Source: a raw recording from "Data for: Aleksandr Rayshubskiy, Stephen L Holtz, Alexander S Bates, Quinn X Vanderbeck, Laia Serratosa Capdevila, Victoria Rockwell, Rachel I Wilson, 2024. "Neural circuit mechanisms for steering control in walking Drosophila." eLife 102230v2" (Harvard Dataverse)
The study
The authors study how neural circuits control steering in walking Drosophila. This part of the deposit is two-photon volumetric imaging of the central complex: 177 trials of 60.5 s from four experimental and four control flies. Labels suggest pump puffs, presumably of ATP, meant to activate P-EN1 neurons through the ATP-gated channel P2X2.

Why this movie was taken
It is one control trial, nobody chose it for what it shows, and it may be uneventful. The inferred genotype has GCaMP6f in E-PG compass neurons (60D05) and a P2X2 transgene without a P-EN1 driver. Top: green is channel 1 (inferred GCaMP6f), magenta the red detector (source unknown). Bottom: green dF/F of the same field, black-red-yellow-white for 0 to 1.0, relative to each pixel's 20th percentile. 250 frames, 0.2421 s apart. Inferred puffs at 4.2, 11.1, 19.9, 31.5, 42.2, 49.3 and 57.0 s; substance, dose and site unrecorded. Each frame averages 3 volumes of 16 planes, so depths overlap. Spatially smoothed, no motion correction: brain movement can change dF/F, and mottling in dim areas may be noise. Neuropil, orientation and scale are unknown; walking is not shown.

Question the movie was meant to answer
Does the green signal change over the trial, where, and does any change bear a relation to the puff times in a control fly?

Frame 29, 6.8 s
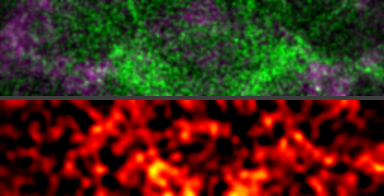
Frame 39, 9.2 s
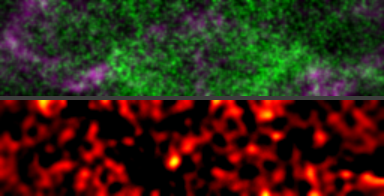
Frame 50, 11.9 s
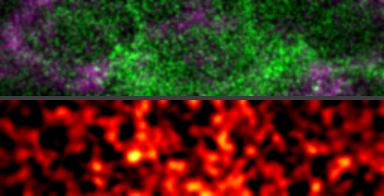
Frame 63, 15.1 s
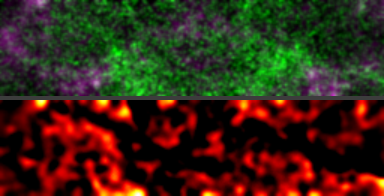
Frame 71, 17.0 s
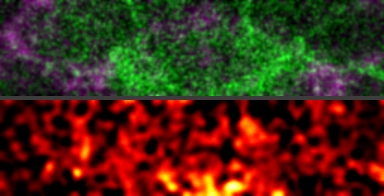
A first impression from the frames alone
E-PG activity makes eleven nearly clock-like passes, with the clear ones all in the same direction. Seen: rises peak about every 5 s (near 6.3, 11.4, 17, 22, 27, 32, 37, 42, 46.7, 52 and 58.6 s). Clear ones travel from the strand side to the opposite flank. Established: E-PG neurons hold one heading bump, and P-EN input moves it during turns. Inference: the bump is repeatedly carried round the ring, at about 70 degrees per second if each cycle is a full turn. Free walking usually varies more, so this regularity suggests stereotyped circling, an imposed rotating scene, or a rhythm generated inside the circuit. The background gives no source for a rhythm.

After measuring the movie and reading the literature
Fly's compass signal sweeps one way, every five seconds
In this one-minute recording from a control fly, activity in the presumed brain compass came round eleven times, about every five seconds and with all eleven passes leaning the same way, which may simply mean the fly was turning steadily, although its turning was not available to check.

What cannot be tested comes first. Ball yaw, any visual scene and the clipped part of the ring are not in these movies, so why the signal moves remains open.

The fly's compass is a ring of E-PG neurons holding one patch of activity that normally moves as the animal turns. In this one control trial the presumed patch returns eleven times between 6.3 and 58.3 s, on average every 5.21 s. The first nine intervals are close to equal, the last is longer. The timing is the same without registration. It is more regular than simulated irregular visits, although a rhythm with 10% scatter would look the same.

Within a cycle the signal is at the right flank and lower centre first and at the left flank about a third of a cycle later. All 11 of 11 passes lean leftward, but only 3 of 11 are significant singly under a fair null, and the first three are weak; over the whole trial the direction is clear. For about 40% of the cycle no clear patch is in view, so complete turns and 69 degrees per second are inferred.

Could processing make this? Averaging three volumes blurs times below a quarter second and overlaps depths, which can merge or hide parts of the ring, but averaging alone should not make an ordered lag of over a second between neighbouring regions (inference). The 20th-percentile baseline and colour scale were bypassed for the main measurements by using the green panel. That panel is itself smoothed. Motion contributes weakly at most: frame shifts share some 5 s structure and red is slightly locked in one strip, yet green locking survives motion regression and is absent in background. Sixty seconds hold only eleven cycles, and the movie was picked for its regularity after viewing.

The one-way series appears in 0 of 5 other movies. Trial 10 of the same fly is nearly as rhythmic, at about 6.8 s, but with 5 visits each way; the other four movies are not rhythmic. This speaks against the simplest story and leaves room for oscillation or a fly-specific rhythm. Puffs fall at scattered phases, with only six testable, while the experimental fly shows puff responses by the same method.

Steady one-way turning remains the best explanation (about 65%), because the source paper (PMC12279373) says the bump generally follows turning and is often moving in such experiments, controls included. Drift without turning is possible (about 13%). What is left as new is only the regularity and single direction, in one trial of one fly.

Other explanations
1. Internally generated one-way drift without matching turning (~13%). For: bump drift is known in darkness and no visual anchor is described. Against: trial 10 of the same fly has no net direction. Yaw needed, cannot be run.
2. Back-and-forth oscillation with the return leg hidden, dim or fast (~12%). For: the ring is clipped and ~40% of the cycle is unseen; trial 10 is rhythmic with 5 visits each way. Against: no return sweep in the visible strip in the main movie, 11 of 11 lean one way.
3. Imposed rotating scene (~4%). The Methods passages read describe none; mixed directions in trial 10 argue against a fixed one. Not excluded by pixels.
4. Brain motion, focus, averaging or display artefact (~4%). For: weak shared ~5 s autocorrelation in frame shifts (0.20-0.25) and a weak red locking in one strip. Against: shift correlations with signal -0.15 and 0.07; motion regression leaves the locking; backgrounds are flat.
5. Puff-driven (~2%). Seven puffs at 6.9-11.6 s spacing against 11 passes, phases scattered, but only six tested.

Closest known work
Nearest, opened in passages: PMC12279373 (source): moving bump in controls and bump velocity following turning are the same; regular, one-way cycling in one control trial is what is left. PMC5440168 (opened in passages): E-PG bump tracks measured turning in darkness, with drift; same mechanism, there with heading measured. PMC12321575 (opened in passages): bump drifts relative to the environment in darkness; Methods also rotate a cue open-loop at 30-200 deg/s; there rotation was imposed, here no cue is described. PMC5306390 (opened in passages): spiking model with spontaneous drift of about 1 glomerulus/s in darkness. PMC9178272 and PMC13167111 (not opened; abstracts only): individual turning bias and handedness; no compass imaging.

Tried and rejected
First registration call failed on a software argument and was redone. Peak count as evidence: rejected, shuffled data give 6-10. Frame-shuffle test of single-pass direction: rejected as too lenient, replaced by one keeping the time-course, where 3 of 11 pass. 'The rhythm is unique to this movie': rejected, trial 10 of the same fly scores alike. Puff locking, red mirroring and motion tested and not supported as causes. Ten literature searches found no report of clock-like spontaneous bump rotation, but they cover only titles and abstracts of open papers.

